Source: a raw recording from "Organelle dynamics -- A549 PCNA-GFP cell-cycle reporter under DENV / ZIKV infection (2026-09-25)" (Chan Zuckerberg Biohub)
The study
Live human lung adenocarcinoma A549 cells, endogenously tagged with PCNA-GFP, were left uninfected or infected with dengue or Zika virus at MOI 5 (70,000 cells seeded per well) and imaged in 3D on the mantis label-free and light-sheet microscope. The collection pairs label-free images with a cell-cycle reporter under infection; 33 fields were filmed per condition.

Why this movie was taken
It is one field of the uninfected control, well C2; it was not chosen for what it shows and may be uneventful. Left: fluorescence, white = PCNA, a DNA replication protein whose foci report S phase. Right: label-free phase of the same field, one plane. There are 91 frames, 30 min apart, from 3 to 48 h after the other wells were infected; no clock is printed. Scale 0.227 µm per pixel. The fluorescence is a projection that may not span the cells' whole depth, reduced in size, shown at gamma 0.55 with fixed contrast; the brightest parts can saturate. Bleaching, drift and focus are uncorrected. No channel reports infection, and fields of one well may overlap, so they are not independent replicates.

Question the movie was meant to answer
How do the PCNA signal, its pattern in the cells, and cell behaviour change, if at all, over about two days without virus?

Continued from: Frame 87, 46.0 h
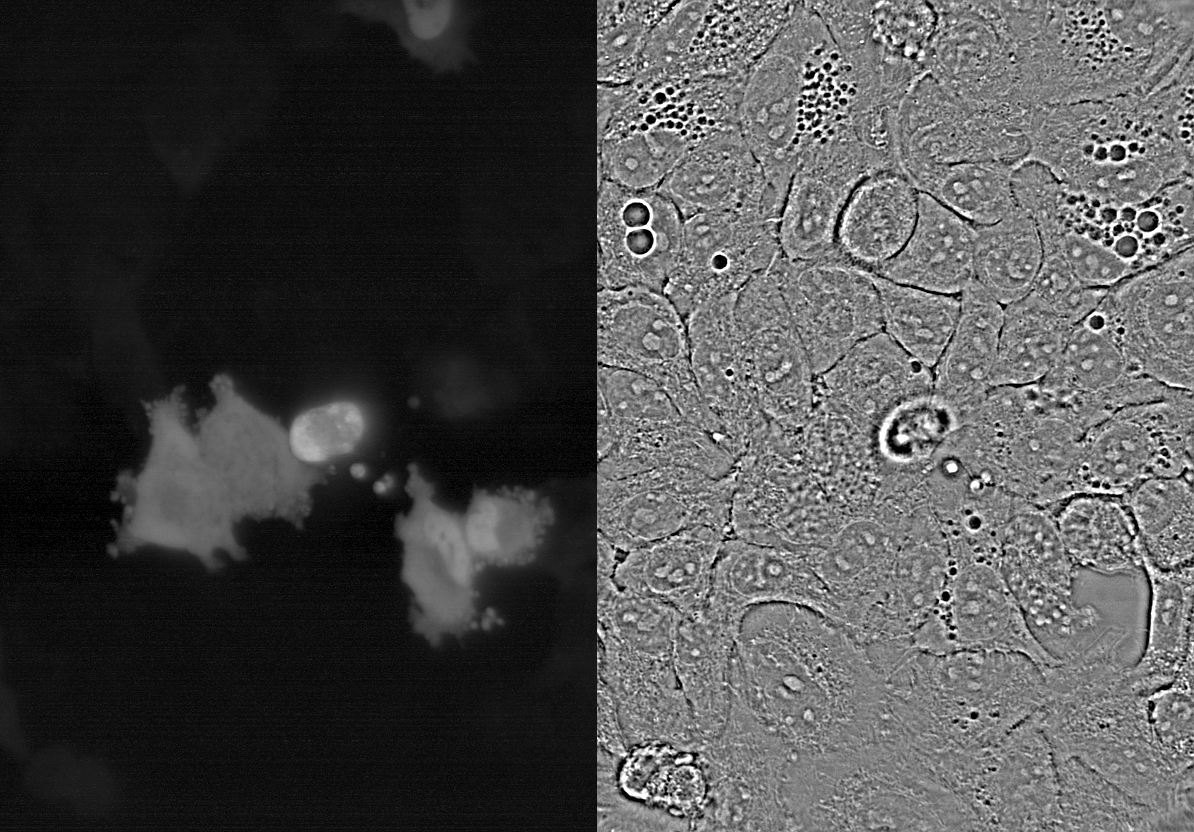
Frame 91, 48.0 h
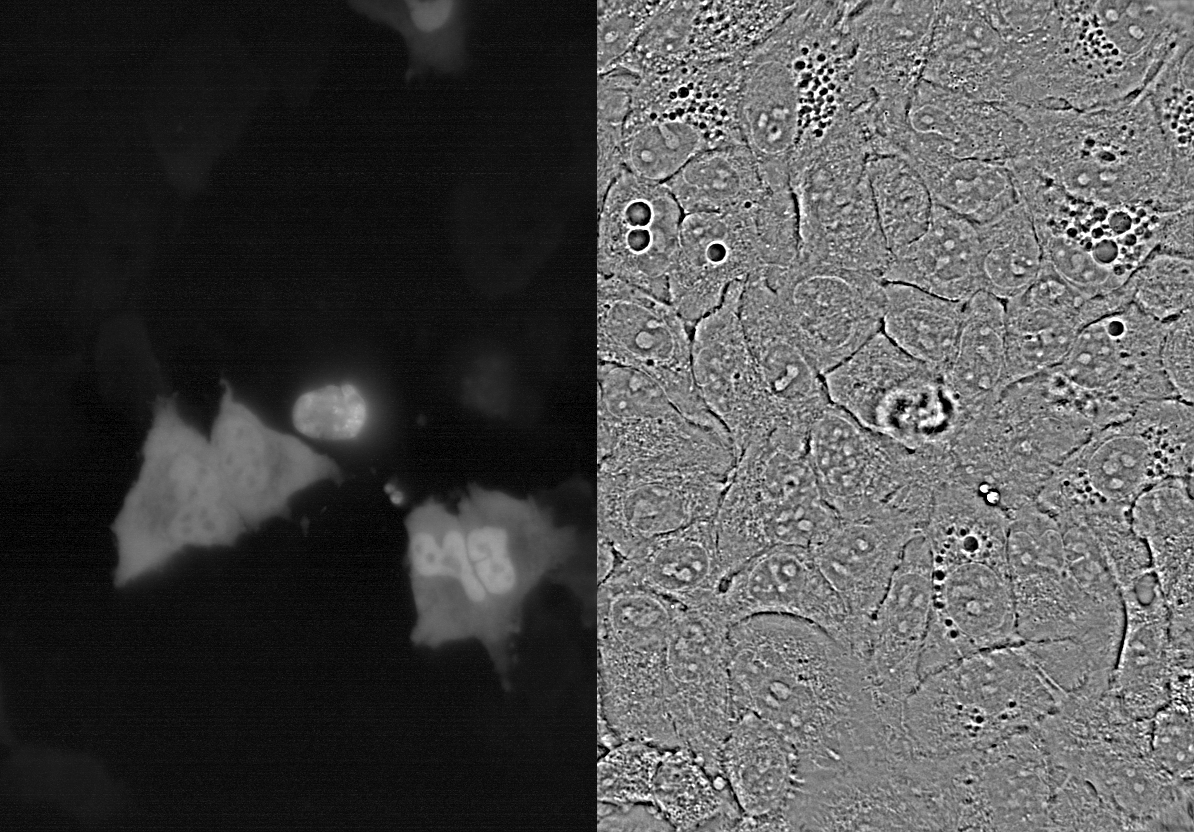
The binucleate cell's progeny now rebuild nuclei, but concentrate PCNA in them only weakly. From 46.5 h, outlines with several small, probable nucleolar holes emerge, two side by side in the left cell and one in the right, so the left cell may again be binucleate or its nucleus deeply lobed. At 48 h, about 2.5 h after cleavage, the clearest of these nuclei hold only about 1.1 to 1.25 times the cytoplasmic PCNA. The other pair enriched it within 30 min, so slightly later mitotic exit no longer suffices; leaky envelopes or weak import could explain it. Extra chromosomes need not be the cause, because a regular-looking division in another uninfected field of this well also left nuclear PCNA barely above the cytoplasm 1.5 h after cleavage. The PCNA-poor oval lies beside the nuclei over granular cytoplasm, so it is probably an organelle-rich zone, not a nucleus. Both cells stop blebbing and spread, though a notched, faint boundary leaves abscission unproven.

The lower pair stays diffuse, as in G1, while nuclei swell, fold and press together. Their spreading helps close the adjacent gap.

The apoptotic cell fragments further into lobes, its PCNA-positive debris persisting. At lower left, one body separates and flattens around a nucleus by 48 h, favouring division over death, although its neighbour stays granular. The round cell above the centre becomes two adjacent compact bodies by 46.5 h, which flatten on either side of a new boundary by 47.5 h, so it probably divided. Replication and division thus persist without virus, with occasional segregation errors and death.

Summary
PCNA tracks the cell cycle here: it is diffuse in G1 and G2 nuclei, gathers into foci as clamps load at forks, and fills the cell after envelope breakdown. Two bright A549 cells completed S phase and cleaved about 7 h apart (by 11.5 and 18.5 h). The first division misfired, leaving one daughter with two nuclei and a partner that probably had none and died around 30 h. The second was regular. The binucleate cell replicated from 22 h; its nuclei finished at about 39 and 44 h, yet entered mitosis together by 44.5 h and cleaved by 45.5 h. One regular daughter replicated from about 27 to 42 h and divided at 45.5 h; her sister began at about 31 h and died at 41 to 41.5 h, probably by apoptosis. Meanwhile, many cells without clear PCNA signal rounded or divided, and spreading neighbours closed the island's gaps into a crowded sheet.

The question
The movie answers this partly. Without virus, PCNA cycles repeatedly between diffuse and focal: granular at 3 h, diffuse in new daughters at 19 h, focal at 34 h, mixed at 41.5 h and diffuse again at 48 h. In the tracked daughters G1 lasted about 8 to 12.5 h. S phase took at least 13 h in the second founder, about 15 h in one daughter, and 17 to 22 h in the binucleate cell's nuclei; HeLa cells followed with a PCNA chromobody averaged 7.2 h (PMC3447815), so replication looks slow here even without virus. Division, migration and gap closure continued, with occasional death. Only two neighbouring lineages and one edge cell were readable, one lineage was abnormal, and most cells lacked clear signal, so population rates and intensity trends cannot be given. Light stress is uncontrolled, and comparison with infected wells is needed.

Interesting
1. Two nuclei in one cell started S phase together (22 h), finished about 5 h apart, then entered mitosis together. The earlier nucleus probably waited for a shared mitotic switch; in other human cells, ongoing replication restrains CDK1 and PLK1 (PMC6039720). The timing is fairly secure, the mechanism here a guess. CDK1 activity sensors, with ATR or WEE1 inhibition, would test whether ongoing replication holds both nuclei back.

2. One daughter's nucleus lost PCNA to its cytoplasm (28.5 to 30.5 h; nuclear-to-cytoplasmic ratio from about 3 to 1.1), refilled to about five times the cytoplasm by 32 h, then the cell died at 41 h. Envelope rupture followed by DNA damage could link these events, but this is one cell and the link is uncertain. An NLS reporter, cGAS and 53BP1 markers, plus a caspase sensor, could test it; lower light doses would check phototoxicity.

3. The binucleate cell's progeny barely enriched nuclear PCNA 2.5 h after cleavage, whereas both regular pairs nearby did so within 30 min. Extra or missegregated chromosomes may impair envelope sealing or import, but a regular-looking division in another uninfected field of this well showed equally weak enrichment 1.5 h after cleavage, so ordinary cell-to-cell variation may suffice. Imaging DNA, lamin and an import reporter across many normal divisions, and after induced cytokinesis failure, would separate these.

